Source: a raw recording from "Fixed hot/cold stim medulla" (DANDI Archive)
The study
The authors use two-photon calcium imaging in live larval zebrafish while the water flowing past them is warmed and cooled, to ask how neurons of the medulla represent hot and cold stimuli.

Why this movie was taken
It is one of many optical planes recorded one after another, each during its own run of the same temperature sequence; it was not chosen for what it shows. The larva is 6 days old, nac -/-, with Elavl3-H2B:GCaMP6s: each small spot is a neuronal nucleus, brighter when its neuron is active. One grey panel is aimed at the medulla (hindbrain) and may include neighbouring regions; it may be rotated or mirrored. Pixels are 0.893 µm (field about 400 µm). The 171 frames cover 0-1068 s, each a 6.3 s average of 15 raw frames, so faster events are blurred. Approximate water temperature: near 24.8 °C to 47 s; 21.2 at 92 s; 24 by 113-147 s; 27.8 at 173-210 s; 30.5 at 223-326 s; cooling to 21.5 by 430 s and 19.8 by 508 s; 25.1 at 641 s; about 30 at 672-771 s; 24.8 at 885 s; 19.8 at 982 s; about 26 from 1013 s. Contrast is fixed; motion and bleaching are uncorrected, speckle is photon noise, and focus can drift.

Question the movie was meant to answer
Does the brightness of nuclei in this plane change with water temperature, and if so, when and where?

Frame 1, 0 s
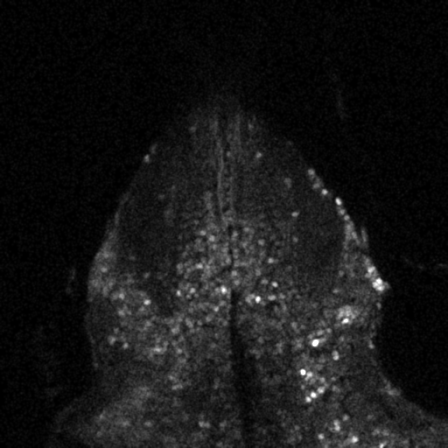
The larval hindbrain converts skin temperature into commands for swimming. In earlier zebrafish work, trigeminal and other somatosensory neurons detect heat through thermosensitive channels and signal to medullary neurons, some of which follow temperature itself and others its rate of change. Here the water will cool, warm and cool again, probing which neurons in this plane fire to heat, cold or transitions. Firing admits calcium, which reaches the nucleus and brightens H2B-GCaMP6s; nuclear calcium lags spiking, so each signal summarises seconds of activity.

The neurons lie in bilateral clusters beside a dark midline cleft, probably ventricle or a cell-poor seam. The large dim lateral territories are probably neuropil, where axons and dendrites meet but nuclei, and so the reporter, are scarce. The tissue tapers at one end, perhaps toward the spinal cord, though orientation is uncertain.

At about 24.8 °C, before the first cooling, most nuclei are dim, while scattered nuclei are bright near the midline and in lateral groups, more strikingly on one side. These may be tonically active neurons or cells with more indicator, and a tilted plane could create the asymmetry. One frame cannot separate these, so it supplies only the baseline, not evidence of temperature tuning.

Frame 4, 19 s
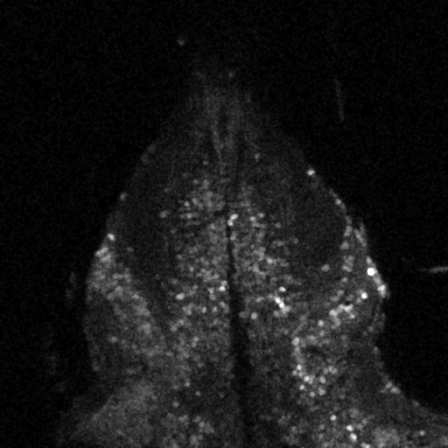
With the water still near 24.8 °C, the nuclei show no thermal response yet; what changes is mainly which neurons the optical section samples. Within 6 s, the medial nuclear columns and the midline cleft between them extend farther toward the tapered end, where fibre-like streaks had been. Lateral nuclear bands change shape around the dim neuropil, and the outline lengthens. Further change by 19 s is smaller, as if the larva or focus were settling, though the cause and direction are uncertain. Firing can brighten nuclei but cannot rearrange tissue boundaries this quickly.

A short row of nuclei beside the cleft, on the side with more bright cells, becomes prominent by 13 s and stays so. These may be spontaneously active neurons, but more likely they are cells newly brought into the section.

The first frame is therefore not a reliable baseline: many neurons there are not the ones sampled now, so the later part of this steady period is the better reference.

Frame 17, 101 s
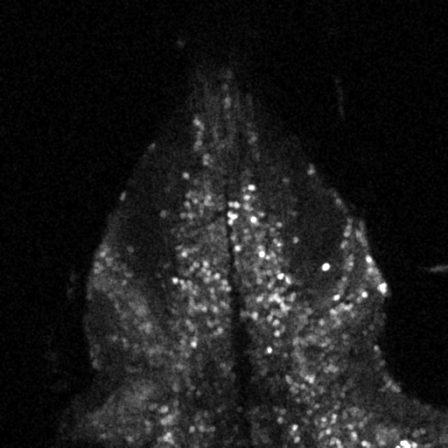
Many medullary neurons become active together around the switch from cooling to rewarming, after a quieter build-up during the cooling itself. From 57 s, as the water falls below 24 °C, nuclei in the medial column opposite the brighter side brighten by about a third, the wide-end cells on the brighter side by nearly half and the opposite lateral band by about a quarter. Cold or falling temperature may recruit them, although slow drift of the section could contribute.

Then, between 94 and 101 s, many medial nuclei flare on both sides of the cleft, along with rows of nuclei flanking the tapered end, where the fibres stay in view. One isolated nucleus in the lateral neuropil, steady and dim throughout cooling, triples in brightness within one 6 s step without moving. That argues for calcium entry rather than new sampling. The lateral band opposite the brighter side dims instead, and so do the wide-end cells, so the rise is not uniform; a small focus shift may contribute to their loss.

The abruptness fits a response to rewarming, a delayed cold response, or a swimming bout recruiting premotor neurons. Nuclear calcium lag and a single temperature reversal cannot separate these; recurrence at later transitions would favour thermal drive.

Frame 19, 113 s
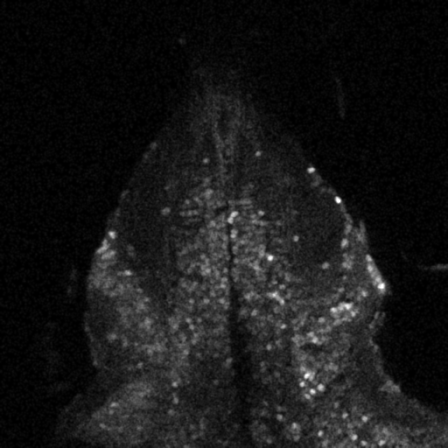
The medullary neurons' shared activity is subsiding as the water finishes rewarming to about 24 °C, so it looks like a brief burst rather than a signal that tracks temperature. Most medial nuclei on both sides of the cleft have already faded by 107 s, as have the rows flanking the tapered end, although the fibres there are still in view. The isolated neuropil neuron stays bright until then and is dim by 113 s. Probably firing stops and calcium is pumped out of the cytoplasm, with the nucleus clearing more slowly, which would suit either a response to the thermal transition or a motor bout.

By 113 s some of the loss is not physiological: the oblique dark seam beside the cleft is fading and the tissue is moving back toward the section sampled at 0 s. Other recordings from this larva, and one from another larva, show a similar shift after each warming, so passive displacement by the warming water is likelier than a struggle.

A small group toward the wide end, on the brighter side, brightens instead. It was also bright at 0 s, in a similar section, so it is probably newly sampled rather than late to respond.

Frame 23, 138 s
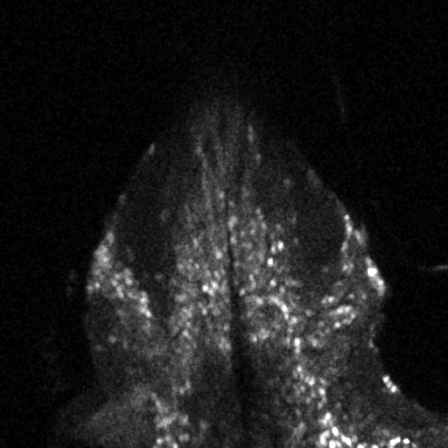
The medulla shows no clear thermal response while the water holds near 24 °C, and for most of this time a different set of neurons is being sampled. By 119 s the section has completed its shift: fibre tracts reach into the medial columns, the oblique seam is gone and the isolated neuropil neuron is out of the plane, so its absence says nothing about its firing. Within this section most medial neurons stay dim through 132 s. The small bright group toward the wide end persists, favouring sustained firing or high indicator, and a short row on the brighter side of the cleft sharpens and then partly fades.

Then, within one 6 s step, the sampled tissue changes abruptly and nuclei look smeared along the body axis. Fibre tracts reach farther into the medial columns, nuclei form an arc around a dim, probably neuropil, core, and bright clusters appear at the wide end on both sides as neighbouring medial tissue darkens. Such smearing and rearranged anatomy mean the larva moved during the average, so some newly bright nuclei are different cells. A struggle could also have recruited premotor neurons, but that is a guess.

Scattered nuclei beside the tapered end at this moment do not form the rows that fired at 101 s, so they do not mark a recurrence of that burst.

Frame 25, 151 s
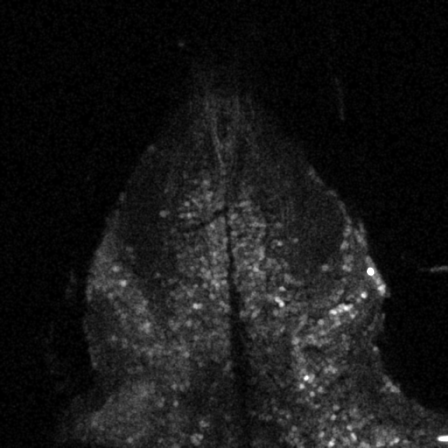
The medulla is settling after the movement at 138 s, and a widespread burst of neuronal activity fades as it does. By 144 s the fibre tracts have withdrawn toward the tapered end and nuclei fill the medial columns again, close to the section sampled at 101 s. Yet many nuclei on both sides of the cleft are still bright, as are the wide-end clusters and the opposite lateral band. This makes my guess of a struggle recruiting premotor neurons more plausible, since nuclear calcium would outlast such a burst by seconds.

The isolated neuropil neuron is back in the section but stays dim, and the rows at the tapered end are silent. Both were strongly active at 101 s, so the two bursts recruit different sets of cells and need not share a cause.

By 151 s most of these nuclei have dimmed, including much of the lateral bands, while the section changes little and the oblique dark seam, perhaps an unlabelled blood vessel, is distinct again. Calcium clearance therefore explains much of the loss. A lateral row and a marginal cell on the brighter side stay bright, so the loss is uneven.

Warming has only just begun, and the activity preceded it, so none of this is evidence of a heat response.

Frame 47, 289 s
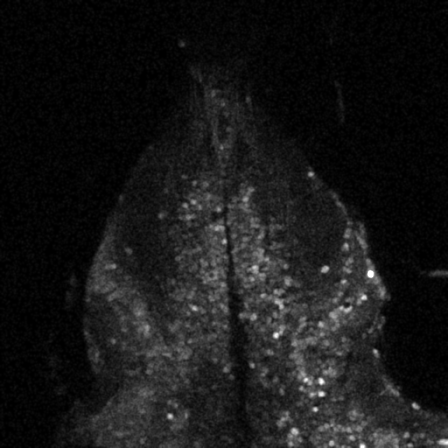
The medullary neurons show no broad, sustained heat response as the water warms to about 30.5 °C and holds there: the medial columns do not brighten together. Warming instead changes which cells are sampled. By 163 s fibre tracts extend farther into the columns and the bright marginal cell and the isolated neuropil neuron are gone; the section stays roughly there until 245 s, then returns close to its earlier depth by 264 s. The same shift followed the rewarming before 119 s, and other recordings show it after warming, so it is probably passive displacement rather than behaviour.

Within the shifted section the activity is brief and local: scattered medial nuclei opposite the brighter side brighten at 232 s, and two adjacent medial nuclei on the brighter side are conspicuous by 245 s. These could be heat-driven neurons, but small drift could also bring them into view.

Once the section returns, the isolated neuropil neuron that fired at 101 s flickers on the hot plateau, reaching about twice its resting brightness at 270 s and again near 289 s. Its neighbours change less, so this is probably calcium rising in that cell. Part of the lateral row is dimmer than at 151 s, though residual depth differences remain possible. The wide-end cluster stays bright through warming and plateau, favouring tonic firing or high indicator.

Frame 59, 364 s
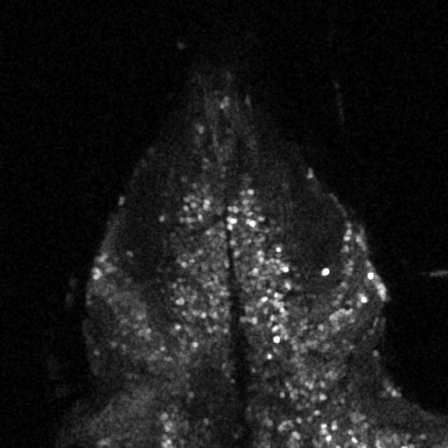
Many medullary neurons become active together as the water starts cooling from the hot plateau. Through 339 s the medial columns stay fairly quiet; by 352 s, with the water near 29 °C, scattered nuclei brighten, mainly on the side with more bright cells, and by 364 s a cluster flanks the cleft toward the tapered end on both sides. The water is still about 28 °C, so falling temperature, or release from heat, is likelier to drive this than absolute cold; a swimming bout remains possible.

The isolated neuropil neuron again joins the burst, having flickered repeatedly on the plateau, most strongly at 302-308 s, so it is not purely cooling-driven. Its return with medial activity, now without rewarming, makes rewarming less necessary to explain the 101 s burst.

The lateral rows brighten little, and the cleft stays put, favouring calcium entry in the medial cells. A few nuclei flanking the tapered end brighten where the rows fired at 101 s, while the section is nearly steady, so they too are probably being recruited. New nuclei at the opposite margin may partly reflect slow focus drift. The wide-end cluster fluctuates and then fades, so my reading of steady tonic firing or high indicator now looks weaker.

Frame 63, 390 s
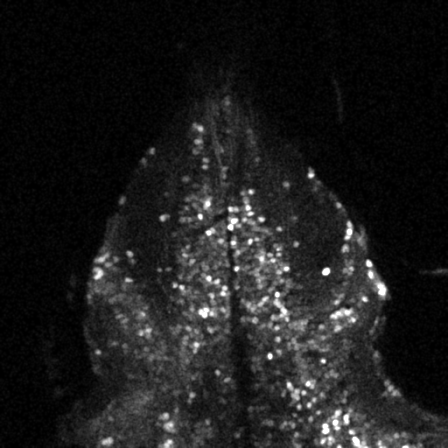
The medulla recruits more neurons as the water cools through about 25.6 °C, and the active set changes. On the brighter side, a chain of nuclei at the medial column's outer edge stays bright to about 371-377 s and then partly fades, including one of its brightest cells. From 377 s, a small cluster across the cleft brightens, followed by the lateral row that was quiet at 364 s, wide-end cells on the brighter side and single nuclei in the opposite lateral band. Early cells may signal the onset of cooling and later ones continued cooling or the lower temperature reached, though this is a guess.

The isolated neuropil neuron stays intensely bright throughout, far longer than in the 101 s burst. Sustained cooling drive fits this better than one brief swimming bout; repeated bouts could also maintain it. The rows flanking the tapered end light up with it, in the same places as at 101 s and with the fibres between them still visible, so these cells probably belong to the same co-active group.

Successive sections match closely here, so most of the handover is real activity. The oblique seam does sharpen, as at 151 s, so a slow drift may still add some marginal nuclei. The wide-end cells' return shows that the fading noted at 364 s was temporary or focus-related.

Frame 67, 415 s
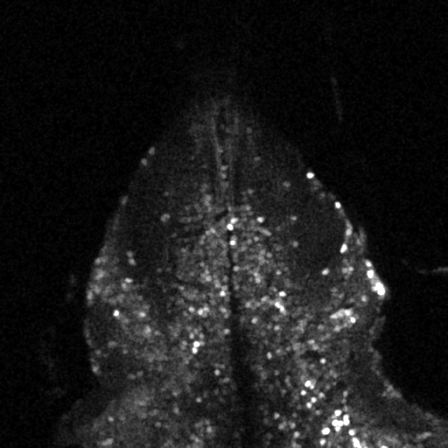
The medullary neurons' cooling-phase burst is subsiding in the medial columns even though the water is still cooling, from about 25.4 to 23.2 °C. Medial nuclei on both sides of the cleft fade from 396 s and lose about a fifth of their brightness by 408-415 s, together with the rows at the tapered end. The isolated neuropil neuron stays very bright to 402 s, then declines without moving; at 415 s it is still about twice its resting level. That suggests firing has declined and nuclear calcium is clearing. These neurons therefore do not simply signal cold; an adapting response to cooling or to release from heat fits better, as would the end of a swimming episode. My 390 s case for sustained cooling drive now needs adaptation added.

Other cells do not follow. The lateral row and wide-end cells on the brighter side stay bright, a small medial group across the cleft persists, and the opposite lateral band holds its level. One nucleus in that band climbs steadily, about threefold from 383 to 408 s, and remains bright. These could be later, cold-preferring cells.

The section changes only slowly here, so these differences are mostly activity.

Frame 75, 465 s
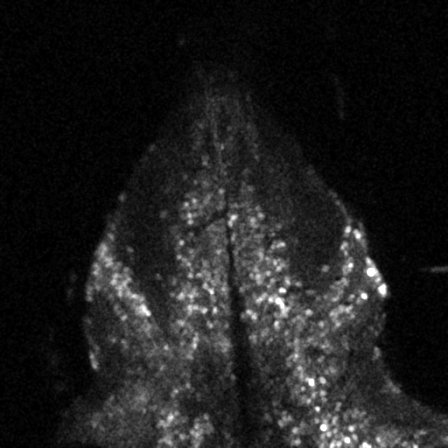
Medullary activity stays raised as the water cools to about 21 °C, and then many neurons brighten together at 465 s. A smaller rise comes first, at 421-427 s, and has largely decayed by 446 s. The isolated neuropil neuron declines throughout to its resting level, so that rise recruits other cells. Even at 440-452 s, the lateral band opposite the brighter side is about 60% brighter than on the hot plateau, and the wide-end nuclei on that side about 75% brighter. The nucleus-poor neuropil brightens by only about 15%, so the indicator's own temperature dependence is unlikely to explain this; cold-driven firing could, although slow drift of the section could contribute.

The small medial group across the cleft fades gradually, weakening my 415 s idea that it prefers cold. The lateral nucleus that became bright by 408 s holds to about 446 s and then fades in place, as if its firing ended.

Between 459 and 465 s the number of bright nuclei rises by more than half, and the lateral band stands out as a compact strip. The cleft and seam hold, so this is probably firing, but nuclei look smeared, so the larva probably moved as well. A short chain at the brighter-side column's outer edge stays bright throughout, fitting sustained firing or high indicator.

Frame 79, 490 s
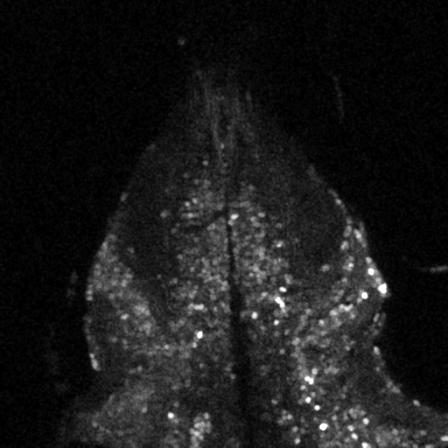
Many medullary neurons fire in a shared burst that began with the movement at 465 s and peaks by 471 s, while the water is nearly steady at about 20.5 °C. Medial nuclei on both sides of the cleft and resolved nuclei in the opposite lateral band are bright while the cleft and seam stay put, favouring calcium entry. The burst decays unevenly, with a smaller rebound at 484 s, and is much reduced by 490 s. With no sharp thermal transition, a struggle or swimming bout recruiting premotor neurons fits best, as I guessed for 138 s, though a cold response remains possible.

The isolated neuropil neuron stays at its resting level throughout, and the rows at the tapered end do not join in. As at 144 s, these cells are left out, unlike in the 101 s and 364 s bursts. A motor explanation here therefore does not carry over directly to those thermal-transition bursts.

One nucleus at the wide end of the medial column, opposite the brighter side, becomes conspicuous by 477 s and stays so, perhaps through longer firing. The lateral strip fades unevenly by 490 s while fibres sharpen at the tapered end, so not all the dimming is calcium clearance. The chain at the brighter-side column's outer edge stays bright.

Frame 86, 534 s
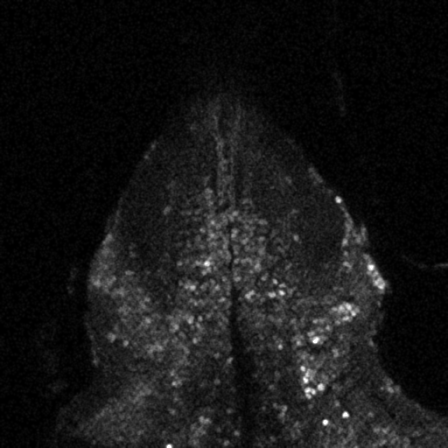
Medullary activity subsides as the water reaches its coldest point, about 20 °C, so most of these neurons do not fire to cold itself. From 484 to 515 s the medial columns lose roughly a quarter of their brightness and the opposite lateral band about as much, while the section barely changes. The brighter-side chain and the nucleus opposite it, conspicuous since 477 s, stay bright, which suggests tonic firing or high indicator in those cells.

At 521 s, soon after slow rewarming begins, the lateral band opposite the brighter side brightens near its outer margin, with a few nuclei beside the cleft, while the anatomy still nearly matches. Calcium entry is therefore likely. By 528 s the section is shifting: the oblique seam disappears, fibres reach into the columns by 534 s, and the conspicuous nucleus vanishes. The same shift followed the warmings before 119 and 163 s, so passive displacement by warming is the likelier cause, and the brief activity before it is not good evidence of neurons driving a struggle.

On the brighter side, the lateral row becomes a compact cluster and wide-end cells form a bright group as the medial chain breaks up. Most of this is probably new sampling, so it reveals little about cold tuning.

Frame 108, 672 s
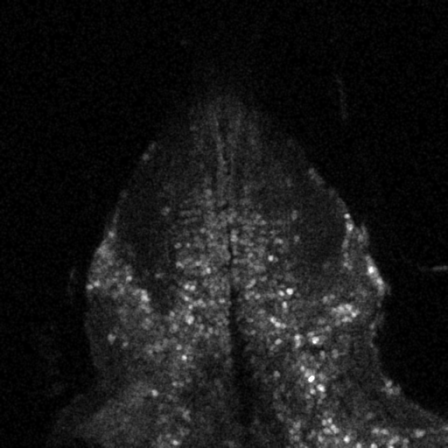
Many medullary neurons become active at 672 s, just as rapid warming brings the water to about 29 °C, whereas the slow rewarming before it evoked no broad response. Medial cells bright at 534 s had mostly faded by 578 s, and the columns stayed fairly quiet through 666 s. Then, within one 6 s step, about a third of the medial nuclei brighten on both sides, with others at the wide end on the brighter side and in a strip of the opposite lateral band.

The section moved twice beforehand. From about 603 to 647 s, while the water was nearly steady, it returned to its earlier depth, lateral nuclei formed an arc around a dim core, and a pair of nuclei beside the cleft lit up. By 653 s, soon after fast warming began, it shifted again and both were gone, as after each earlier warming; the pair's loss is thus probably sampling. The 666 s and 672 s sections match well, including the compact lateral cluster, so the new brightness is mostly calcium entry.

Fast heating could drive these neurons. The striped look of the medial nuclei is also present in quiet frames of this section, so it is no sign of a struggle, although a swimming bout cannot be excluded. My 289 s conclusion may hold only for that first warming.

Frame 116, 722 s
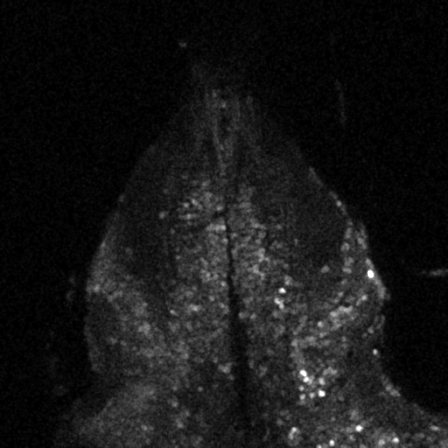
The medullary neurons' shared activity fades while the water stays near 30 °C, so most of the cells active at 672 s do not simply report heat. At 678 s three nuclei at the outer edge of the medial column opposite the brighter side flare amid largely unchanged anatomy, favouring calcium entry. By 685 s they are dim, along with much of that side's lateral band and many medial cells. A brief response to fast warming fits, as does a motor bout; nuclear calcium would outlast either by seconds.

A wide-end group on the brighter side instead stays bright throughout, with its cells varying individually. Sustained heat drive is possible, but this region was also bright in cooler water. A medial nucleus on that side, dim from 678 to 697 s, is bright again at 704 s, perhaps from renewed firing as the section begins to move.

By 716 s the oblique seam returns and the compact lateral cluster spreads into a row, so the section has shifted back. The bright marginal cell that reappears is therefore weak evidence of heat tuning. The pair beside the cleft, bright at 603-640 s in a similar section at 25 °C, stays dim now, so it may be less active in warm water.

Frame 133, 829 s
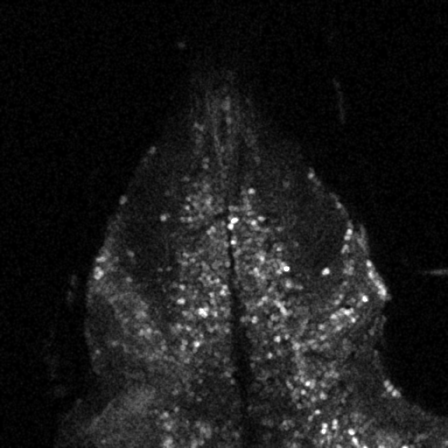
The medullary neurons repeat the cooling-onset burst: activity is low and patchy on the hot plateau, then spreads as the water falls from 30 to about 26 °C. One brief exception comes at 729 s, when a group in the medial column opposite the brighter side and nuclei of its lateral band brighten for a single 6 s step. Otherwise only scattered nuclei fluctuate through 779 s. At 792 s a few beside the cleft flare briefly, by 810 s medial cells and the brighter-side lateral row begin to rise, and by 829 s many nuclei are bright in both columns.

The isolated neuropil neuron, apart from small flickers at 735 and 754 s, stays at rest through 823 s, then more than doubles in place, as at 352-364 s. Recurrence at a similar phase strengthens release from heat or falling temperature as the drive, and makes my purely motor alternative less likely, though cooling could itself trigger swimming.

The cleft and oblique seam hold, supporting calcium entry, and the nuclei along the tapered end light faintly in the positions that fired before. A marginal cell dims at 792 s and is bright again by 798 s, so it is not lost. The opposite lateral band rises by about a quarter, less than the medial columns, so recruitment is uneven.

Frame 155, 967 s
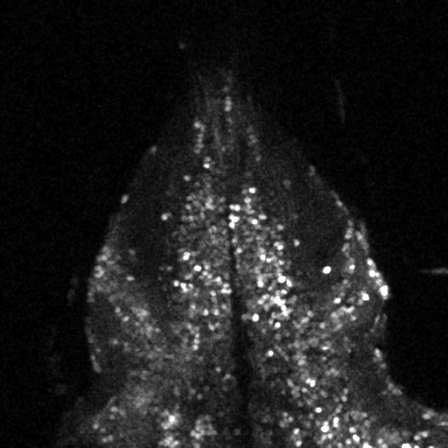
The medulla's cooling-onset burst dies away as the water levels off near 25 °C, and activity rebuilds when cooling resumes, ending in a strong shared burst near 20 °C. Medial nuclei dim from 854 s and are quiet by 873 s, as is the isolated neuropil neuron; the water falls only about one degree between 829 and 885 s, so this lull fits the end of a cooling drive as well as adaptation. From about 898 s nuclei brighten again. By 924 s a pair beside the cleft and the brighter-side chain rise, wide-end clusters and the opposite lateral band climb more slowly, and after a partial lapse at 949-955 s many nuclei in both columns are intensely bright at 967 s.

The neuropil neuron, at rest to 955 s, flares in place, and the rows flanking the tapered end reappear in their 101 s and 390 s positions, with the fibres still visible. Although the seam is less distinct, the section is otherwise little changed, so calcium entry explains most of this.

No hot plateau immediately precedes this burst, so release from heat is not required, and neither is rewarming. Falling temperature or cold could recruit these neurons, as perhaps at 101 s. The peak comes when fast cooling is already over, so cold-triggered or spontaneous swimming remains possible.

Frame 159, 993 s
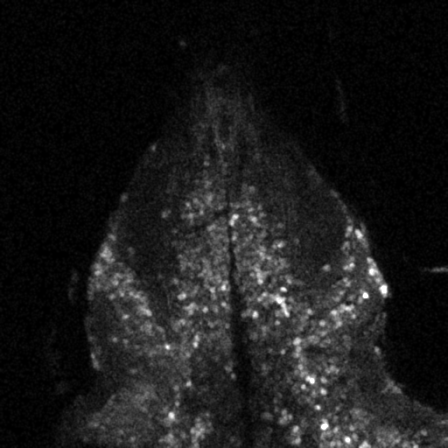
The medullary neurons' second cooling-phase burst dies away around the water's minimum near 20 °C, so most of these cells do not report cold steadily. The medial columns are nearly as bright at 974 s as at 967 s, then lose about a quarter of their brightness by 980-993 s. The isolated neuropil neuron and the rows at the tapered end fall sooner, already dimmer at 974 s; the neuron is back at rest by 986 s without moving. Probably firing stopped around 967-974 s and nuclear calcium cleared over seconds to tens of seconds, as after adaptation or a motor bout.

Clearance is uneven: a pair beside the cleft and the brighter-side chain stay bright to 986 s, then weaken, perhaps after longer firing. The lateral band opposite the brighter side peaks at 974 s, one step after the medial burst, and fades more slowly, so it stands out by 993 s. Those cells may be recruited later or hold their calcium longer.

Rewarming has begun by 993 s without a new shared burst, further weakening rewarming as the cause at 101 s, though a lagging response could still come. The oblique seam and fibres remain in view, so refocusing explains little of the loss before 993 s.

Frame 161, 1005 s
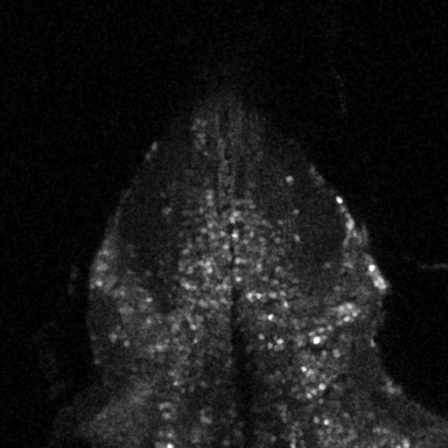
Many medullary neurons are active by 1005 s, as the water rewarms quickly through about 23 °C, and the section shifts at the same time. At 999 s medial nuclei on both sides, the brighter-side chain and much of the opposite lateral band are dimmer, with the seam fainter. Calcium is probably still clearing, but the section has already begun to move, so the two cannot be separated.

By 1005 s the seam is gone and fibres reach into the columns, the arrangement that followed each earlier warming and that also follows warming in other recordings. Passive displacement is therefore likelier than a struggle. Within this section the medial nuclei are about a quarter brighter than when the same section was quiet at 540-590 or 685-691 s. A row of nuclei beside the cleft and a few deeper in the brighter-side column stand out, and an isolated neuropil nucleus toward the tapered end is visible. Some of these cells are newly sampled, but the overall rise suggests that firing has begun. The marginal cell is probably only a sampling effect.

The timing fits a response to fast warming, as considered at 672 s; a spontaneous or heat-triggered bout is also possible.

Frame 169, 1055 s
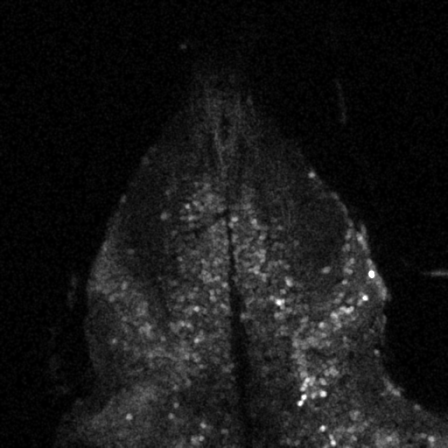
Many medullary neurons fire in a brief shared burst as the water rewarms rapidly, then fall quiet as it reaches about 26 °C. The activity seen at 1005 s continues: at 1011 s, near 25 °C, medial nuclei on both sides of the cleft, a small group deeper in the brighter-side column and isolated neuropil nuclei toward the tapered end brighten further while the section holds still. By 1018 s most have faded in place to the level seen in earlier quiet periods, so calcium probably entered and then cleared. A response to fast warming fits, and the similar burst at 672-678 s, also during fast warming and in this section, supports it. A swimming bout remains possible, and the displacement alone does not argue for one.

The columns stay quiet through 1037 s, while a lateral nucleus and the wide-end cells on the brighter side remain bright, suggesting sustained firing or high indicator.

From 1049 s the section drifts back as warming ends: fibres withdraw, the seam returns and the compact lateral cluster spreads into a row. The medial nucleus and marginal cell conspicuous by 1055 s may therefore be newly sampled.

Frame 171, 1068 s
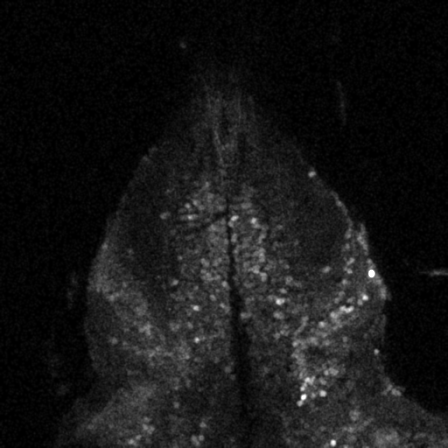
The medullary neurons end the run without a new shared burst, as the water stays near 26 °C. With the cleft, seam and lateral row in place, several medial nuclei fade modestly by 1062 s; the isolated neuropil neuron on the brighter side is in the section and stays at its resting level. The medial nucleus conspicuous at 1055 s weakens but remains visible, so declining calcium may add to the sampling effect I suggested. The marginal cell stays bright, and because it has repeatedly appeared with this depth, high indicator or tonic firing fits better than heat tuning.

At the wide end, a small cluster opposite the brighter side appears while a nearby nucleus is lost, and cells on the brighter side also change; drift probably contributes.

Across the run, shared activity is transient and often falls near thermal transitions, but also occurs without them and around movement. No broad population follows heat. The lateral band and wide-end cells opposite the brighter side rose in each cooling and were dimmer in warm water, so they are the best candidates for cold-related activity, but the section drifts with temperature too. Separating thermal, motor and sampling effects needs motion correction and a behavioural record.

